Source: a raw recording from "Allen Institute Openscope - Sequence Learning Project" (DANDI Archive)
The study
Head-fixed mice on a running wheel passively watch three 2 s greyscale natural movie clips (A, B, C) while four visual cortical areas are imaged by two-photon microscopy at two depths each. Random-order sessions come before and after training sessions, in which A-B-C repeats for 50 min, then 20 min of random order follows. It asks whether neurons come to predict a learned sequence.

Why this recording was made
It is one of many, not chosen for its content, and may be uneventful. It is a training session, repeats 25-35 of 500, 2 min in, with two earlier training sessions on record. Awake male mouse 684475, 107 days old, Cux2-CreERT2;Camk2a-tTA;Ai93(TITL-GCaMP6f); primary visual cortex, 270 µm deep. GCaMP6f in upper-layer excitatory neurons brightens when a cell fires. Left: fluorescence. Right: dF/F against each pixel's median in this clip, 0% black to +32% white; flickering speckle is noise. 142 frames over 59.25 s, each averaging 4 raw frames; 1.21 µm pixels; smoothed, motion-corrected by the authors. Clips run back to back: A starts at 0.8 s, B at 2.8 s, C at 4.8 s, repeating every 6 s. Running speed is listed as 0 throughout.

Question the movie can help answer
Which cells, if any, change brightness, when, and is there any relation to the clips?

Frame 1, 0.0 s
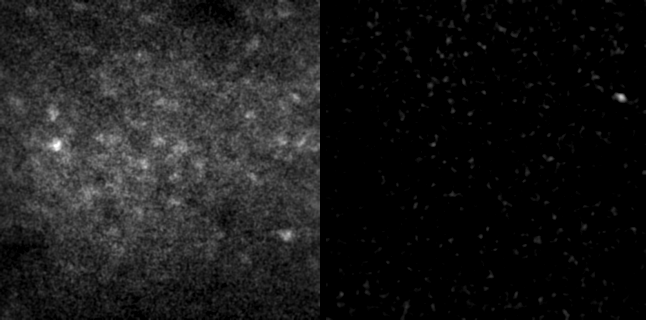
These are excitatory neurons of upper primary visual cortex, 270 µm down, probably in deep layer 2/3 or close to layer 4. Spikes open voltage-gated calcium channels; the calcium binds GCaMP6f, so a firing cell brightens within tens to a few hundred milliseconds and then fades over several hundred more. Thalamic and local recurrent inputs drive these neurons, while inhibitory interneurons, unlabelled here, keep their firing sparse. In other work each neuron answers only particular features, so a clip should recruit few cells, at particular moments. The mouse has already had two training sessions of A-B-C, so the experiment asks whether recurrent or feedback connections now carry an expectation of the next clip.

At this moment clip C is in its last second, the mouse is listed as stationary, and the population is mostly quiet. One soma-sized spot stands well above its own median in dF/F, matching a modest cell in the fluorescence image, so this neuron has probably just fired. The brightest cells show no such rise: they sit near their usual level, and their brightness probably reflects more indicator or higher resting calcium. The diffuse glow between somata probably comes from dendrites, axons and out-of-focus cells. A single active cell cannot yet be tied to clip C; the same cell must respond on later repeats.

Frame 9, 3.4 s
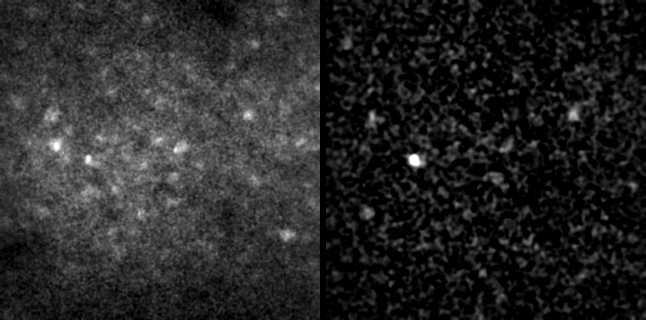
Clip A, then clip B, each coincide with a different small set of neurons firing. About 0.5 s into A, one neuron low in the field flashes and is nearly back to baseline 0.4 s later, as a short burst would leave it. A central neuron instead keeps climbing until about 1.3 s into A and has mostly faded by B's onset; GCaMP6f rises faster than that to a single burst, so this cell probably kept spiking while some feature drove it. By 0.6 s into B, a different neuron is strongly active and a few others weakly so.

The cell active at the end of C fires again about 0.9 s into A, so it is not selective for C alone. Between the somata, dF/F is low late in C, higher during A, lower at the A–B switch and higher again in B. That could be shared drive to dendrites and axons, though slight axial motion could mimic it. The change scales with how bright the local tissue is, so stray light from the screen, which would add evenly, is unlikely. Only repeats can separate clip responses from spontaneous firing.

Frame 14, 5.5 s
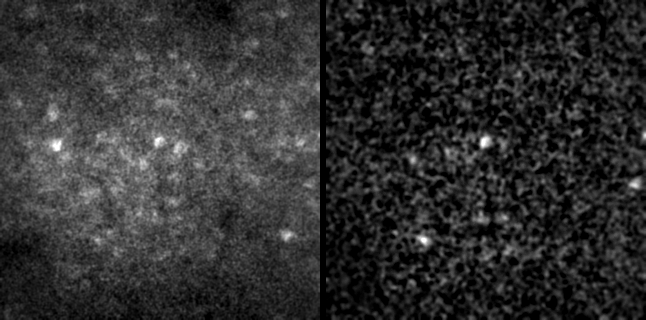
Activity passes from one small group of neurons to another through clip B, nearly stops, then in clip C returns partly to neurons that fired in A. The neuron that was strong 0.6 s into B fades over about 0.8 s. One neuron on the right, weak at first, peaks 1.0 s into B and is almost back to baseline 0.4 s later, as after a brief burst; another just below it fades more slowly, so it probably fired longer or later. By 1.8 s into B almost no cell stands out, so B's closing images seem to drive few neurons here.

About 0.2 s into C a central neuron brightens, and it is stronger at 0.7 s, joined by one low in the field and one or two at the right edge. The central cell is the one that climbed through A, and the low cell is the one that flashed 0.5 s into A, so neither is selective for a single clip; both clips may contain features they respond to, or they fire spontaneously. The neuropil rises too, the third clip in which it climbs after onset. That favours shared drive, perhaps triggered by the abrupt image change. With 0.4 s sampling, early firing cannot be called prediction.

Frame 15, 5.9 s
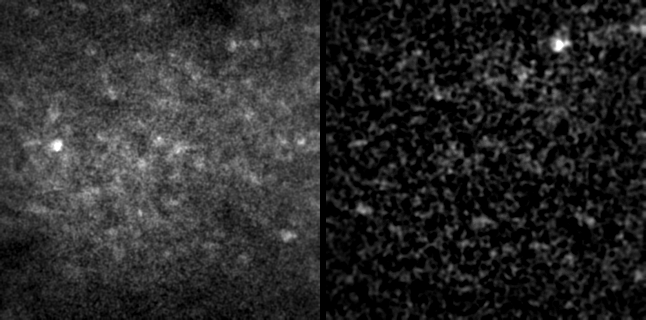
Clip C is now driving a different neuron: about 1.1 s into the clip, a cell in the upper right that was at baseline 0.4 s earlier is the strongest in the field. Its sudden rise, also visible in raw fluorescence, fits a burst of spikes begun within the last few hundred milliseconds, probably as some feature reached its receptive field. The small signal joined to its side could be a proximal dendrite or a neighbouring cell.

The central neuron, the low one and the clearest of those at the right edge have dropped to near background. In other work GCaMP6f decays about this fast after a few spikes, so these cells probably stopped firing soon after the last frame. The field is well registered from one frame to the next, so movement within the plane does not explain the loss. A further cell at the right edge, higher up, is beginning to rise weakly. The handover resembles clip B's, but only C's next repeat can show whether this order is reproducible.

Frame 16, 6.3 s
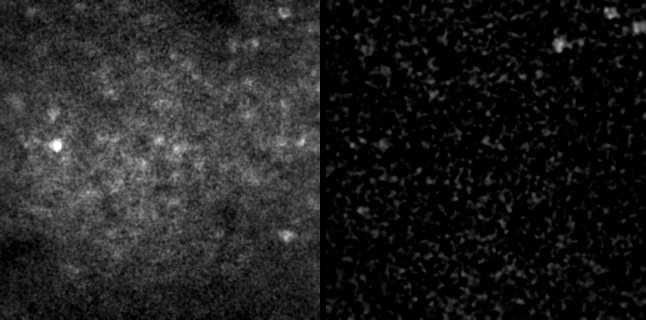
Clip C's activity is moving on again: the upper-right neuron is recovering from its burst while a neuron nearer the top right corner begins to fire, about 1.5 s into the clip. The first cell has lost a large part of its dF/F in 0.4 s but is still clearly raised. Its spiking has therefore probably stopped or slowed, leaving calcium to be pumped out and to unbind from GCaMP6f. The corner neuron now also stands out in raw fluorescence as a bright rim around a dark centre, the cytoplasmic indicator around its nucleus, so it probably fired within this interval.

A cell at the upper right edge is also active. It was already rising at 5.9 s and is a different cell from those at the right edge that fired early in C and then fell silent.

Between these cells the neuropil has dimmed, as it had late in the previous C. Shared drive may weaken toward C's end, though axial motion could still contribute.

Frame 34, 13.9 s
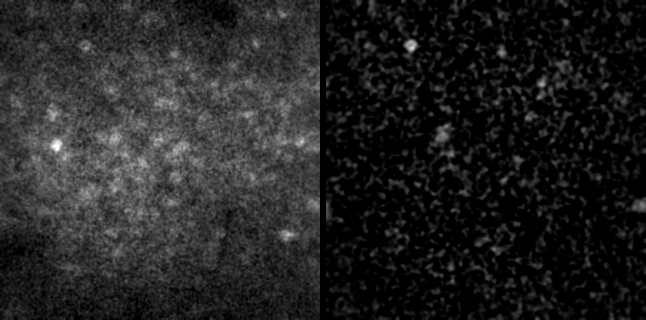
A small group of neurons is firing about 1.1 s into the third clip A. The strongest, at upper left, has a bright rim and darker centre, as expected when GCaMP6f fills the cytoplasm but is largely kept out of the nucleus. A broader patch near the centre is weaker and could be a soma with dendrites, or a cell partly out of focus. The upper-left neuron showed no such rise at 1.2–1.3 s into either earlier A, so it is not a reliable response.

In between, activity stayed sparse, but two neurons kept their place in a clip. The low neuron that flashed 0.5 s into the first A fired again about 0.3 s into the second, and the right-hand neuron that peaked 1.0 s into the first B fired again 0.9 s into the second; neither needs chance to explain it, though two repeats prove little. The neuron left of centre that was strongest 0.6 s into the first B instead fired in C, building from 0.5 to 1.0 s. The bright lower-right neuron rose weakly late in B, and none stood out late in C.

The neuropil again dipped at the A–B switch and late in C, fitting clip-locked drive. It was also low 0.8 s into the second A, so my claim of a rise after every onset was too general.

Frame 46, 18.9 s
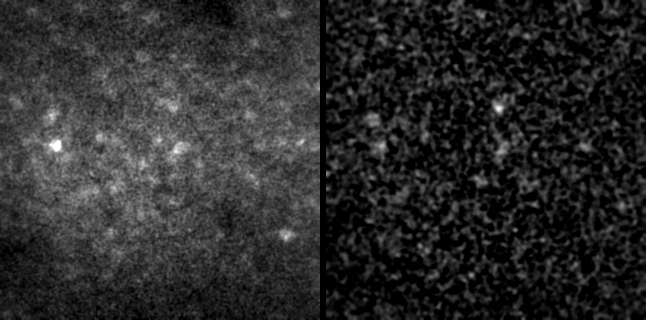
The population passes through two quiet spells and two brief bouts of firing, with partial agreement with earlier repeats. The upper-left neuron's burst in A is gone 0.8 s later. Few cells stand out 0.7 s into B, but at 1.6 s the bright lower-right neuron and one left of it are active. That lower-right cell also rose 1.7 s into the previous B, so a feature late in B may drive it, although it is still raised at C's onset. A row of central neurons is weakly active 0.4 s into C. One of them is the central neuron that fired early in the first C, a weak repeat.

Now, about 0.1 s into A, a neuron above the centre is strongest. The habitually bright left cell and its neighbour rise modestly, and one central cell is raised again. Given visual delay and frame averaging, this could be late-C drive, A's onset or spontaneous firing, so it is not evidence of prediction.

The neuropil dips again late in A and later in C, and in B it climbs from an intermediate level at 0.7 s to its highest at 1.6 s, where the first B had already dimmed. Part of its variation may follow the clips, but not all of it.

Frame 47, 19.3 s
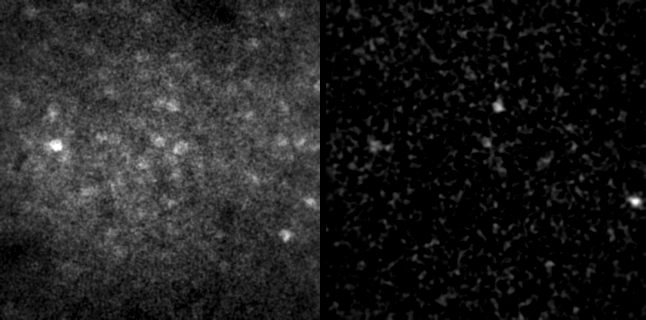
About 0.5 s into clip A, activity has narrowed to two clear neurons. One at the right edge, below mid-height, was at background 0.4 s ago and is now the strongest in dF/F. It has also become visible in raw fluorescence, so it probably burst within this interval, after A began. A cell at exactly this place rose weakly 0.5 s into the first A and 0.2–0.6 s into the third, though not in the second. Three early rises in four As fit a visual response to A's opening images with varying strength, although chance is not excluded.

The neuron above the centre is still clearly raised. After one brief burst GCaMP6f would probably have faded more, so it may have kept firing across A's opening. The weak central activity has moved mainly to a neighbouring cell. The signal near the habitually bright left cell lies on its flank, so slight brain movement could explain it.

The neuropil has dropped, although it was higher early in the first A, so a fixed clip-locked signal is not the whole explanation. The low neuron that flashed early in the first two As is silent now, so its response is unreliable.

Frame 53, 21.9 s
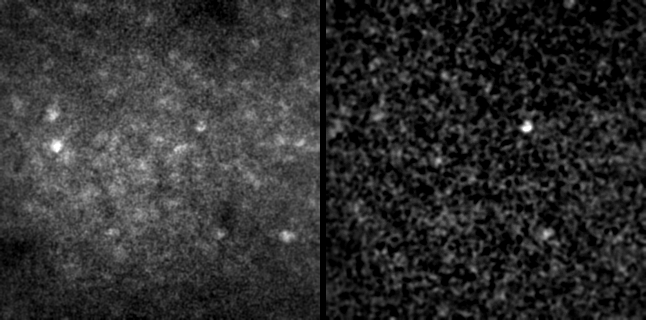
A neuron beside the habitually bright left cell fires the strongest burst of this interval in the second half of clip A. It is weakly raised 1.0 s into A, exceeds the dF/F scale at 1.4 s, drops sharply by 1.8 s, then keeps a small, fading signal well into B. A thin process lights up from its side at the peak, probably a dendrite carrying calcium from back-propagating spikes. The slow tail suggests a large calcium load or a few later spikes. The upper-left cell active 1.1 s into the previous A was a different neuron, so this burst repeats nothing seen before.

The right-edge and above-centre neurons were near background by 1.0 s into A, so their firing was brief.

Now, 1.1 s into B, a neuron right of centre has burst within the last 0.4 s. A lower-right cell rises weakly, as it did at 1.4 s into A. Both times the neuropil also rose, so shared drive, or slight axial motion, could explain that weak signal.

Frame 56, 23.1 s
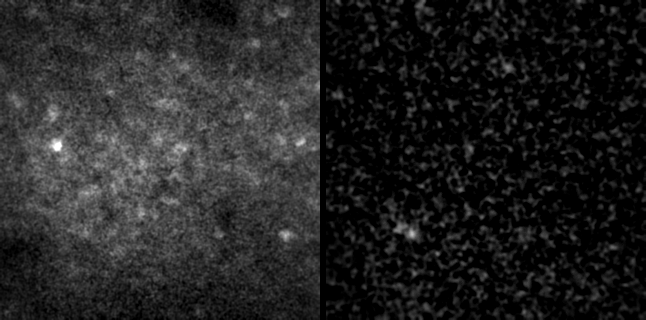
Firing passes between single neurons through the end of clip B, then reaches a low-left pair as C begins. The neuron right of centre loses about half of its dF/F within 0.4 s, holds that level at 1.9 s into B and is back to background early in C, so a few later spikes probably followed its burst. The weak lower-right cell is gone by 1.5 s although the neuropil is still raised, so shared drive alone explains it poorly. A neuron below the centre then flashes and fades, and a central one bursts about 1.9 s into B. My suggestion that B's closing images drive few neurons was therefore too general.

About 0.3 s into C, the central neuron is nearly back to baseline while two adjoining low-left spots, probably neighbouring somata, rise from background. That fits a response to C's onset, but late-B drive or spontaneous firing could also explain it. The neuropil has been falling since the middle of B, whereas it rose through the start of the first C, so any clip-locked part of it is not the only influence.

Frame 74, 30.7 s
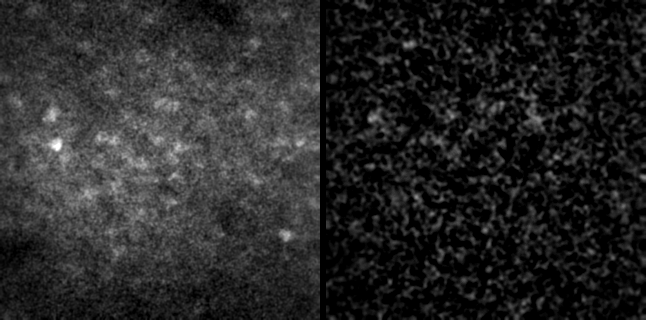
Strong firing late in clip C and early in A gives way to a sparse clip B, then to weak, diffuse activity. About 1.6 s into C, a neuron near the top right corner exceeds the dF/F scale, while one right of centre fires less strongly. The corner neuron that fired 1.5 s into the first C lies about one to two soma widths away and is a different cell, so this is not a repeat. The present cell is still weakly raised 0.8 s into A, as expected of a large calcium load or some continued spiking. By then a central neuron is strongly active, with a weaker cell to its left. It is the same central neuron that climbed through the first A, so features of A may drive it on some repeats.

Few cells stand out 0.1 or 1.4 s into B, but at 0.9 s the right-hand neuron that fired at this point in the first two Bs is active again, a third match, joined by a weak rise of the top-right cell. In the next C the neuropil is raised at 0.6 and 1.9 s, and the top-right neuron stays silent throughout, so it does not answer every C. The late-C neuropil dip I described is weak on this repeat, so fluctuating network state or slight axial motion probably also contributes.

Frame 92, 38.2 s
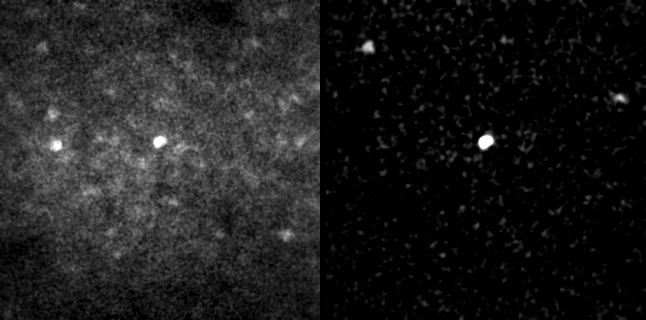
One lower-right neuron keeps an unusually long hold on activity, then two other neurons burst strongly through the next clip A. The lower-right cell peaks 0.7 s into A, at about three quarters above its baseline, is strong again at A's end, still raised 0.4 s into B and strong again 1.7 s into B. GCaMP6f from one burst would have faded by then, so it probably fired repeatedly across both clips, joined late in B by a neuron above it. By 0.9 s into C it is silent, while an upper-left cell, a low cell and, weakly, one near the top right corner are active.

An upper-right neuron fires late in C, dips at A's onset and bursts about 0.6 s into A, brightening by more than half. It was also active late in C and 0.9 s into A at the start of the recording. It is fading when the central neuron exceeds the dF/F scale 1.4 s into A, after climbing for about 0.8 s, probably from many closely spaced spikes. This is the same central neuron that climbed to a peak 1.3 s into the first A and fired 0.8 s into the A at 24.8 s, so clip A probably drives it, though it was silent in the previous A. The neuron beside the habitually bright left cell, which peaked 1.4 s into an earlier A, is quiet now, weakening any clip-locking of that cell.

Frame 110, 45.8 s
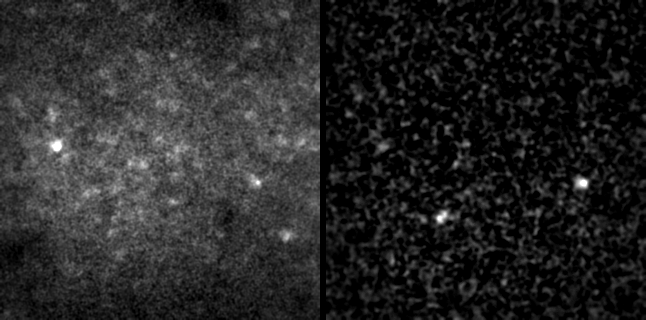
The network fires in isolated bursts again, and two neurons recur at matching points in a clip. The central neuron's large burst has cleared by 0.7 s into B, so its spiking must have stopped soon after the peak. A low neuron then fires 1.1 s into B, and by 1.5 s it is fading while three more, stacked from the centre downward, have burst together. All are gone by B's end, and near silence follows through most of C.

About 0.5 s into the next A, a neuron above the centre fires strongly. It is the neuron that was raised at this point in A four repeats earlier, which hints at clip-locking, although it was then already active at A's onset and was silent in most other As. The habitually bright left cell itself exceeds the dF/F scale 1.3 s into A, so its high resting signal still leaves room for spiking. The central neuron is silent, although a burst like its last at 1.4 s should still show, so that response is unreliable.

Now, 1.0 s into B, a right-hand neuron and one below and left of the centre are active. The right-hand neuron first rose 0.2 s into B and has recovered after a dip; it is the same cell that faded slowly after 1.0 s into the first B, so B may drive it on some repeats.

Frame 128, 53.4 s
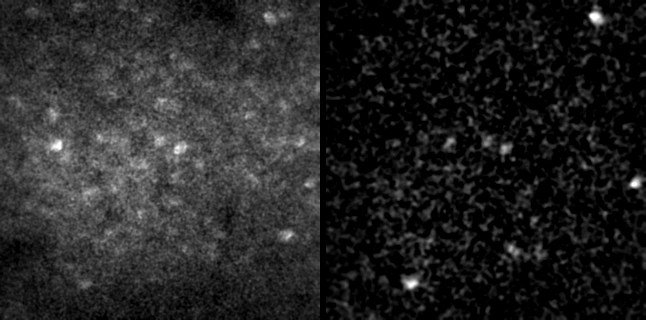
Clip C now brings the closest match between repeats so far. About 0.6 s into C, a right-edge neuron is strongly active and central ones weakly. The right-edge neuron is the one that fired 0.7 s into the first C, and it fired at 0.7 s in the previous C too, then together with the same low neuron as in the first C. Shared image features probably drive it, although it was weak or silent in the Cs between. The low neuron now active is a different cell, farther down the field.

Other repeats appear. The low-left pair rises weakly 0.3 s into the previous C, as it did four repeats earlier. The right-hand neuron that fired 1.0 s into B is silent at B's next onset, then active again at 1.3 s. A neuron left of centre bursts 0.8 s into A, where it was weakly active four repeats earlier, and fires again 0.9 s into B.

The top-right neuron fires 1.5 s into C, as it did in one earlier C, yet exceeds the dF/F scale from 0.9 s into the next B, together with a central neuron. Its activity is therefore not specific to late C; its remaining signal in the current C, like the central cell's, may be carried over from B. After near silence at B's onset, more cells are active together than in most earlier frames.

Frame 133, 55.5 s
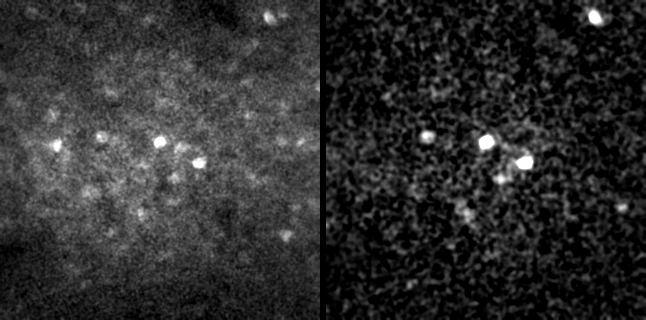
The population is near its busiest: clip C again drives the top-right neuron late, and clip A then recruits a strong central group. The right-edge neuron peaks 1.0 s into C and fades. The top-right cell fades by then, which supports carry-over from B, then fires afresh and exceeds the dF/F scale at 1.4 s. The same cell fired at about 1.5 s in two earlier Cs, but it was silent or weak in the others and fired as strongly in B, so this is a moderate hint of clip-locked drive. It stays high 0.7 s into A, probably through continued spiking.

Elsewhere in C, a neuron below centre flashes at 1.0 s, while one left of centre climbs to a peak at 1.4 s. Both weaken by C's end.

Between 0.2 and 0.7 s into A, two central neurons jump from near background beyond the scale, with a weaker cell to their left. The left one of the pair and that weaker cell are the same two neurons that fired together 0.8 s into A five repeats ago; the central cell has now fired in the middle of four of ten As, the best hint that A drives a neuron here. The right one of the pair last fired clearly late in a C, so A is not its only occasion. The neuropil rises too, so shared network drive may contribute. None of this demonstrates prediction.

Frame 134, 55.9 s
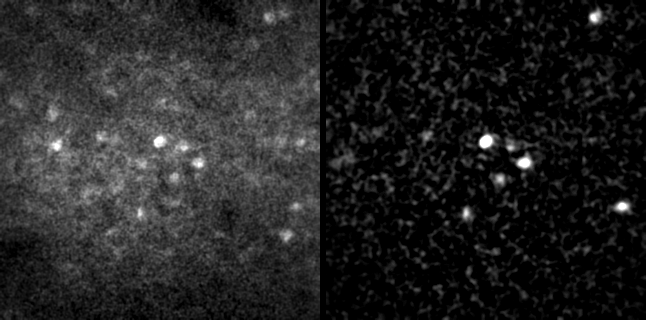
Clip A's central group is splitting 1.1 s in: some neurons hold their activity while others drop out. The two strongest central cells still exceed the dF/F scale. The left one stays very bright in raw fluorescence, so it probably kept spiking. The right one has dimmed there, so it may already be slowing from a large calcium load. Their weaker left companion is nearly back to background, as after a brief burst, and the top-right neuron is finally fading, so its firing has probably slowed or stopped.

New drive reaches a lower-right neuron near the edge, which was weak 0.4 s ago and is now strong. It is the cell that fired repeatedly from 0.3 s into an A four repeats ago and on through the next B, so it can be active in A, but its timing and duration vary too much for a clear clip response. A neuron below centre stays moderately active, and one between the two strong cells rises modestly.

The neuropil has fallen meanwhile, so the shared drive I suggested does not account for this sustained or new firing; cell-specific input is more likely.

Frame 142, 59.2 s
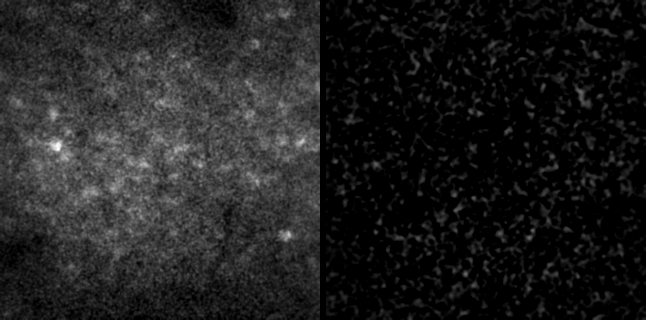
Clip A's central group shuts down within about 0.4 s, then one right-hand neuron carries most of the following activity before the network goes quiet. By 1.5 s into A, the right-edge and below-centre cells are nearly gone and the central pair is much weaker; by 0.3 s into B the pair is at background. Their spiking probably stopped just after the last frame, though the lower neuropil may reflect slight axial motion that exaggerates the drop.

The right-hand neuron begins to rise 1.5 s into A and is already at full strength, about 40% above baseline, at 1.9 s, before B starts. It fades to under half of that 0.8 s into B, then brightens strongly again at 1.2 s, probably a fresh burst. The same cell fired 1.0–1.3 s into the first B and into each of the last three, but in none of the six between, a good hint of clip-locked drive on a minority of repeats. Its burst in late A is as large as the one in B, so it is not exclusive to B.

A few scattered cells rise weakly at C's onset, probably from late-B drive or spontaneous firing. By 0.4 s into C none stands out, so early central firing in C is unreliable. The recording ends too soon to test C's later responses, and nothing here demonstrates prediction.

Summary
Thalamic, local and feedback inputs drive these upper-layer excitatory neurons, while inhibition probably keeps firing sparse. Spikes admit calcium, which brightens GCaMP6f briefly; single spikes are often missed in this mouse line (PMC8060029). For most of the 59 s, none to a few neurons stood out at a time, separated by quiet spells. From about 52 to 56 s up to ten were active together.

The first A, B and C (0.8–6.8 s) recruited small sets that partly overlapped: a central and a low neuron fired in both A and C. Later bursts included a neuron beside the habitually bright left cell (20.2 s), one right of centre (21.9 s) and one at the top right (24.4 s). A lower-right neuron fired repeatedly across A and B (31.1–34.9 s), an upper-right neuron burst at 37.4 s and a central one at 38.2 s. A vertical row of cells fired at 40.3 s.

The top-right neuron fired in B and again late in C (51.7–55.5 s). A central pair burst in A (55.5–55.9 s) and was at background by 57.1 s. No cell stood out at 59.2 s.

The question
Partly answered: some cells do follow the clips, but unreliably. A right-edge neuron fired clearly 0.6–0.7 s into C at 5.5, 47.5 and 53.4 s, three of nine Cs. A central neuron fired in the middle of A at 2.1, 25.6, 38.2 and 55.5 s, four of ten. A right-hand neuron fired 1.0–1.3 s into B at 3.8, 45.8, 52.1 and 58.0 s, four of ten, and a neighbour above it did so at 3.8, 9.7 and 27.7 s. The top-right neuron fired late in C at 24.4, 48.3 and 54.2 s, but as strongly in B at 51.7 s; the corner cell at 6.3 s is a different neuron. Of 80 cell-sized spots that brightened, 15% kept their timing across repeats beyond shuffling (p < 0.01), against 1–2% in a random-order recording of the same mouse and 24% in another A-B-C session. The neuropil also follows the clips weakly, lowest late in A. Many bursts did not repeat. A repeating order cannot separate a response to the current clip from expectation, so prediction is untested.

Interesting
1. The right-hand neuron answered the first B and the last three, with six silent repeats between. In other mouse V1 work, natural-movie responses are brief episodes with steady timing and varying gain (PMC8397750). Arousal or eye position may set that gain; this is a guess. Its trace across all 500 repeats, aligned with pupil and eye position, would test it.

2. The central pair bursts together in A (55.5–55.9 s), while their weaker left companion drops out earlier. The pair's left cell and that companion also fired together in A at 25.6 s, which favours shared visual input; mutual excitation is possible. Trial-by-trial correlations beyond clip timing, then paired recordings or single-cell photostimulation, would test it.

3. The habitually bright left cell has high resting fluorescence yet rose about a third or more above it at 44.1 s. It may overexpress GCaMP6f, which buffers calcium, or fire steadily. The high baseline is certain; the explanation is open. A high-resolution stack checking for nuclear filling, and targeted electrical recording, would separate these.

